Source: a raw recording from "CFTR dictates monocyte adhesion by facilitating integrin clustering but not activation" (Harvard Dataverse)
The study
The authors ask how CFTR, the channel mutated in cystic fibrosis, bears on monocyte adhesion and integrins. Flow-chamber recordings were made on three days, with or without the chemokine CCL2 and with 0, 10 or 50 µM CFTR inhibitor.

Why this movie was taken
It is one of many fields recorded to compare monocyte behaviour under flow across these conditions; it was not chosen for its content. 'Adherence' names the assay, not what each cell does. Monocytes (source not recorded for this assay; human blood monocytes elsewhere in the study) are in a chamber that the paper describes as coated with P-selectin and ICAM-1. Inhibitor compound and timing, shear stress and time since perfusion began are unknown. No CCL2 is inferred from the folder label. Greyscale is transmitted light with DIC-like relief; nothing is fluorescently labelled, so integrins cannot be seen. Dark bands at top or bottom appear to be channel walls. Flow direction is inferred as right to left. Single field, 30 raw frames, 0.1 s apart (inferred), 0 to 2.9 s; 512 x 512 px, about 0.97 µm per pixel (inferred). Fixed contrast, no registration or shading correction. The short span limits judging whether a cell is lastingly attached.

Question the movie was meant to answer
How do monocytes treated with CFTR inhibitor, without CCL2, behave on the coated surface under flow?

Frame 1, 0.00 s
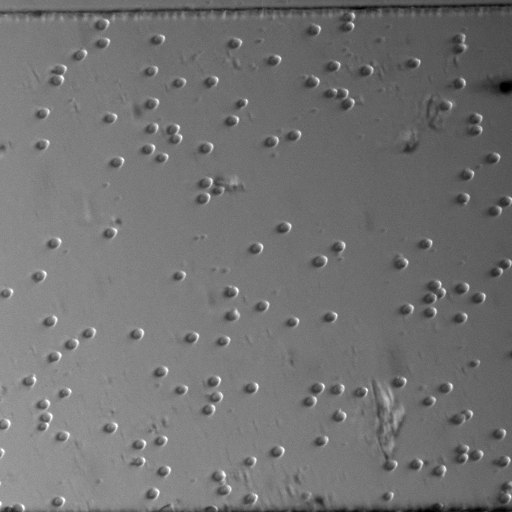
Monocytes leave the blood by first tethering to P-selectin through their PSGL-1, whose fast-forming, fast-breaking bonds let them roll. Signals from chemokines, and in part from selectin engagement itself, then switch the integrins LFA-1 and Mac-1 to a high-affinity state that grips ICAM-1 and arrests the cell against shear. This chamber supplies both ligands but, going by its label, no CCL2, so any firm adhesion would have to rest on selectin bonds, selectin-derived signals or integrins that were already active. CFTR is inhibited, which tests whether the channel normally influences that switch; one inhibitor-treated field can describe the behaviour but cannot assign it to CFTR without the untreated fields.

Right now, well over a hundred monocytes are at or very near the coated floor, scattered from wall to wall, singly or in pairs and small clusters. Nearly all are compact and round, roughly 10–13 µm across, with no evident flattening or broad lamellipodia, so they have not visibly spread; a few carry a small bump that could be a protrusion or attached debris. Clusters may reflect cells capturing one another from flow, or simply chance and patchy coating. A still frame cannot separate rolling, arrested and merely settled cells; displacement along the inferred right-to-left flow will.

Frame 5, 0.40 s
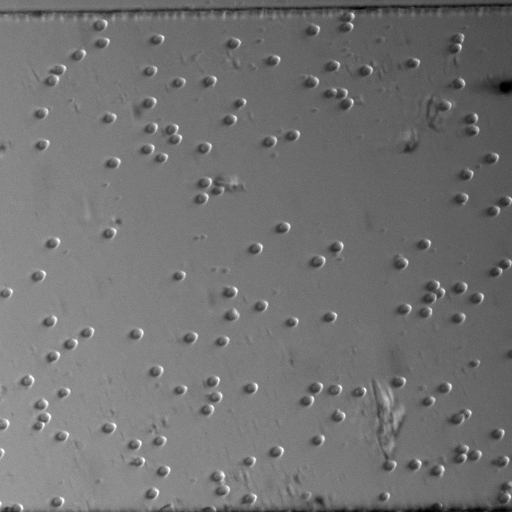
Most monocytes are held at the wall but not stopped: they creep downstream, as expected if P-selectin–PSGL-1 bonds break at the rear while new ones form in front. Over 0.4 s typical cells shift about 1–2 µm leftward, while surface marks stay put, so the cells, not the stage, are moving. A minority advance 4–5 µm, roughly 10 µm/s, and a few show no measurable movement. Cells carried freely near the wall would normally travel much faster, although the shear here is unknown.

Travel is uneven. One cell below the cluster of four makes almost all of its 4–5 µm advance in the first 0.2 s, about 2 µm in each 0.1 s and briefly blurring, then drops to about 3 µm/s, which suggests a tether failed and other bonds caught the cell. In one upstream-wall-side pair, one cell slides past its slower partner, so touching cells need not be joined. The near-stationary cells may be integrin-held or merely between steps; 0.4 s cannot distinguish these.

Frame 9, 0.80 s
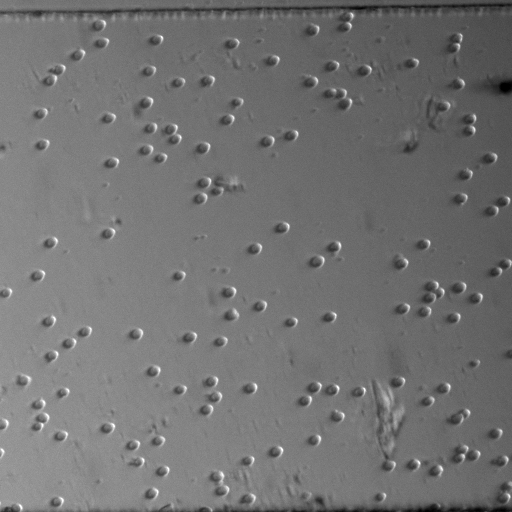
The monocytes keep rolling slowly, with no visible general shift toward arrest: the typical cell moves about 1 µm downstream in 0.4 s, or roughly 2.5–3 µm/s. That steady, drag-driven creep fits continuous breakage and renewal of P-selectin–PSGL-1 bonds. I see no clear release into the stream and no spreading.

The cell below the cluster of four that surged at the start now gains only about 1 µm, so something has caught and braked it, most simply fresh tethers. The surge has passed to a different cell, farther upstream below the cluster, which gains about 4.5 µm, moving fastest in the first 0.1 s and slowing step by step. A few others, including one near the lower wall, gain 3–4 µm. Such surges probably follow the loss of a few load-bearing bonds, with fresh tethers catching the cell.

A minority hardly move, including the cell with a bump upstream-side of mid-field and a small cell farther upstream. Integrin grip, dense selectin bonds or a surface defect could each hold them. Members of the cluster of four differ by less than 1 µm, so they may be joined or simply roll at similar speeds.

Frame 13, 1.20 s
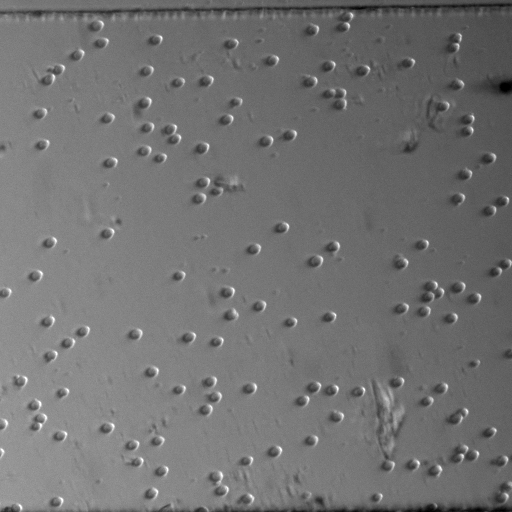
The monocytes keep rolling in a stop-and-go way, and the surges are brief. One cell on the upstream side near the lower wall gains about 6 µm, more than half of it in the first 0.1 s, then slows to an ordinary creep. The lowest cell of a small cluster near the upper wall likewise makes most of its 4–5 µm advance early. This braking probably reflects tethers failing and new P-selectin–PSGL-1 bonds taking the load, although the bonds themselves are invisible. Most others creep about 1 µm, with no evident release or spreading.

One cell near the downstream end shows that such travel includes real turning. As it advances about 3 µm, mostly by 1.0 s, its rim changes: bumps come into view on its side and leading edge that were not visible at 0.8 s.

The cell with a bump and the small upstream cell still do not measurably move, so their holds outlast a typical pause between surges. Dense selectin bonds, active integrins or a surface defect all remain possible. Within the tight cluster on the upstream side, one member advances nearly 2 µm while its neighbours gain about 1 µm or less, which slightly weakens the idea that they are rigidly joined.

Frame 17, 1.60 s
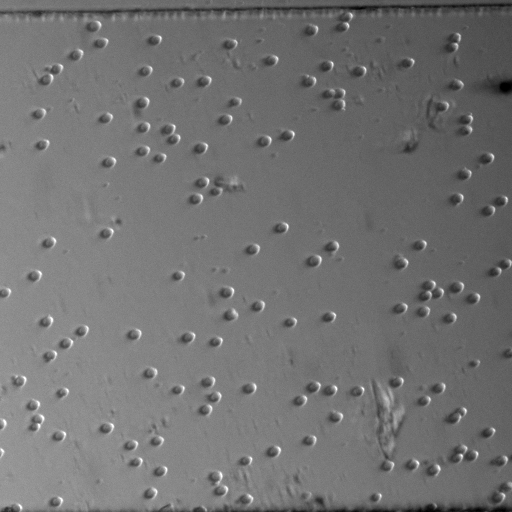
The monocytes are still rolling, and as a population they show no visible shift toward arrest: most creep about 1 µm downstream in 0.4 s, with no evident release or spreading. A cell among the upper downstream group advances nearly 4 µm and gains most of this late, whereas the lower cell of the trio beside a surface mark moves nearly 3 µm in fairly even steps. The same adhesion can therefore give jerky or smoother travel, probably depending on how many P-selectin–PSGL-1 bonds share the load.

One slow cell near the upper wall shows a small bump more prominently as it advances about 1 µm. Faint spots were already present on that edge at the start, so this is more likely an existing feature turned or lifted into clearer view by rolling than a new protrusion.

The bumped mid-field cell and small upstream cell remain fixed. Several other slow cells touch surface marks, so physical snagging or uneven coating may explain some delays without invoking integrins.

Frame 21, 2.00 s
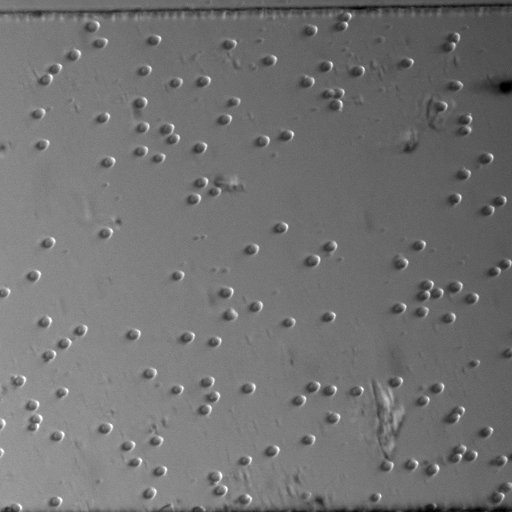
The monocytes are still rolling rather than progressing visibly to arrest. Most move about 1 µm downstream in 0.4 s, and the fastest gain about 3 µm, so the 4–6 µm surges of earlier intervals are not evident here. The population's mean advance has eased from about 1.3 µm in the first 0.4 s to about 1.0 µm, because fewer cells surge and not because more have stalled. That lull may only reflect chance in when loaded P-selectin–PSGL-1 bonds fail; it does not show that adhesion is strengthening. One cell downstream of the large surface mark covers nearly 3 µm in small, fairly even steps, as if several bonds were sharing its load.

The lowest cell of the three-cell cluster near the upper wall moves almost 3 µm while its two partners shift less than 1 µm. Its adhesion to the floor, rather than attachment to its neighbours, therefore seems to set its speed.

The bumped cell and the small upstream cell have now held for 2 s. The bump keeps its orientation, so that cell is not visibly turning in place, although integrin grip, dense selectin bonds and a surface defect all remain possible.

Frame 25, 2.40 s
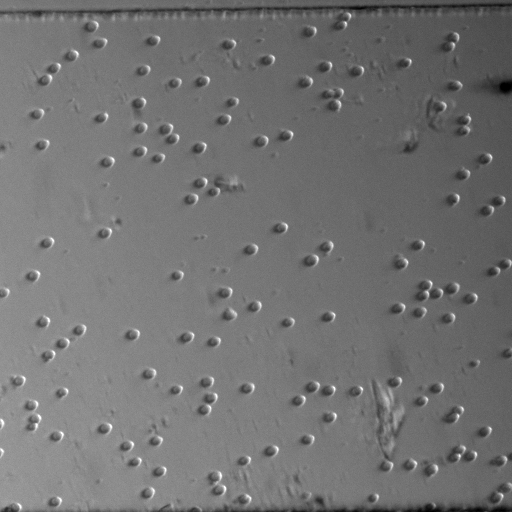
The monocytes are still rolling, and surges of a little over 3 µm have returned in a few cells, fewer and smaller than at the start. One cell downstream of the large surface mark gains about 3 µm: it speeds up to 13 µm/s in the second 0.1 s, then slows over the next two steps, as though a few bonds failed and new P-selectin–PSGL-1 tethers progressively took up the load. This is the cell that crept more evenly before, so smooth and jerky travel need not mark different kinds of cell.

The upper cell of a mid-field pair shows the reverse order: it creeps about 1 µm in 0.2 s, then covers nearly 2.5 µm in the next 0.2 s. A slow stretch is therefore not proof of integrin arrest. Most other cells creep about 1 µm, without evident spreading or release.

The bumped cell and the small upstream cell remain fixed at 2.4 s. They differ from the slowest creeping cells, which still advance measurably over a second or so, but what holds them is unresolved.

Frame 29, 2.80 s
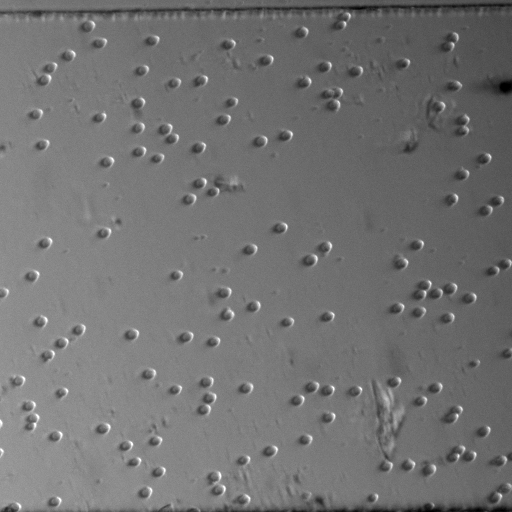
The monocytes are still rolling slowly, but one near the upper wall, downstream of the wall-side pair, makes the largest surge I have measured. It creeps at first, then advances roughly 8 µm in all: more than 5 µm between 2.6 and 2.7 s, or over 50 µm/s, and about 2 µm in the next 0.1 s as it slows. It stays in the near-floor population, so several P-selectin–PSGL-1 bonds probably failed in quick succession before others caught it.

Most cells gain only about 1 µm. In the tight upstream cluster, one member advances nearly 3 µm while two neighbours shift about 0.5 and 1 µm, further weakening the idea that this cluster is rigidly joined.

The bumped cell and the small upstream cell have held for 2.8 s, and no cell evidently spreads. Without CCL2 and with CFTR inhibited, this field shows mainly slow, uneven rolling with a few sustained holds; whether inhibition altered integrin arrest needs the matched untreated fields.

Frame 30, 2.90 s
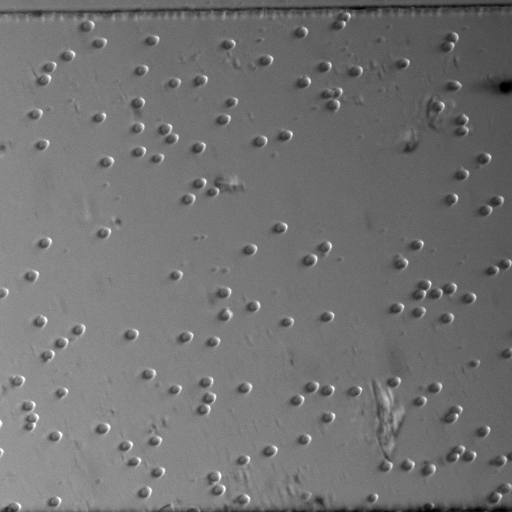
The monocytes end the recording still rolling unevenly, with a local slip rather than any change across the population. The fastest, a cell near mid-field with a small bump of its own (not the fixed bumped cell), advances roughly 2 µm downstream in this 0.1 s, close to 20 µm/s. A cell upstream of the lower mid-field trio gains about 1 µm. Most others shift by half a micrometre or less, about the limit of measurement here, so their apparent stillness is not evidence of arrest.

The cell that surged near the upper wall now gains only about 0.5 µm, supporting recapture by fresh P-selectin–PSGL-1 bonds, though those bonds are invisible.

The fixed bumped cell and the small upstream cell have held for all 2.9 s. Nothing evidently spreads or detaches. These inhibitor-treated cells without CCL2 therefore mainly roll slowly and jerkily; how long the rare holds last, and whether CFTR inhibition shaped them, remains open.

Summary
P-selectin–PSGL-1 bonds can hold monocytes at a surface while rapid breakage and renewal let drag move them downstream. Activated integrins binding ICAM-1 can then stop them. From 0 to 2.9 s, well over a hundred compact monocytes stayed close to the floor. They typically moved 6–10 µm (median about 8 µm), or 2–3.5 µm/s. The fastest travelled about 16 µm, and four stayed fixed.

Progress was often jerky: one cell near the upper wall surged about 8 µm, mostly between 2.6 and 2.8 s, then slowed, probably as new tethers took the load. Large surges were commonest in the first 1.2 s, and the moving cells' mean speed fell by about a sixth between the two halves. The number of nearly stalled cells did not rise, so this was not a visible shift toward arrest. No cell clearly spread or was released into the stream. Rolling is mainly inferred from slow, wall-held travel, but one cell near the downstream end visibly turned as it surged at 0.7–1.0 s, bumps shifting around its rim and then staying put as it stalled. Other cells could still slide.

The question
Partly answered. The inhibitor-treated monocytes without CCL2 mainly move slowly and unevenly along the surface; comparing 0.00 s with 2.90 s shows this most clearly. The bumped mid-field cell, the small upstream cell, a smooth cell on the downstream side and one member of an upstream pair hold throughout. Two untreated same-day fields without CCL2 look alike (median travel about 8–9 µm), whereas in an uninhibited field with CCL2 nearly all cells moved under 1 µm. Slow rolling is therefore not peculiar to the inhibitor, and arrest is possible in this assay. Still, 2.9 s cannot establish lasting arrest, the molecules are invisible, shear is unknown and fields vary, so these few fields cannot settle whether CFTR inhibition changes adhesion.

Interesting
1. Four cells stay fixed to within measurement without labelled CCL2, one beside a partner that advances about 4 µm. They form a separate class: the slowest moving cells still creep about 3 µm. The small upstream one is well below normal cell size and might be debris. Pre-active integrins, dense selectin bonds or surface defects could hold them; in neutrophils P-selectin can activate nearby β2 integrins within a second [PMC9692129]. The holds are clear; their cause is uncertain. Longer recordings with integrin-blocking antibody, or P-selectin without ICAM-1, would test this.

2. Some initially fast cells brake progressively: one in the lower downstream half moves about 8 µm by 0.8 s, then only about 1–2 µm between 1.6 and 2.9 s. This could be early arrest or simply the end of a surge. In rolling neutrophils, breaking one tether makes the cell jump forward [PMC4928115]. I am confident of the slowing, not its meaning. Tracking for minutes with integrin-activation reporters would distinguish these.

3. Touching cells behave differently. One upstream pair travels 13–14 µm together, another pivots in apparent contact, and a tight upstream cluster loosens as one member lags its partners by about 6 µm. Coupling could be adhesive, hydrodynamic or coincidental; confidence is moderate for the motion, low for mechanism. Compare pair and single-cell speeds, with and without PSGL-1 or L-selectin blockade.

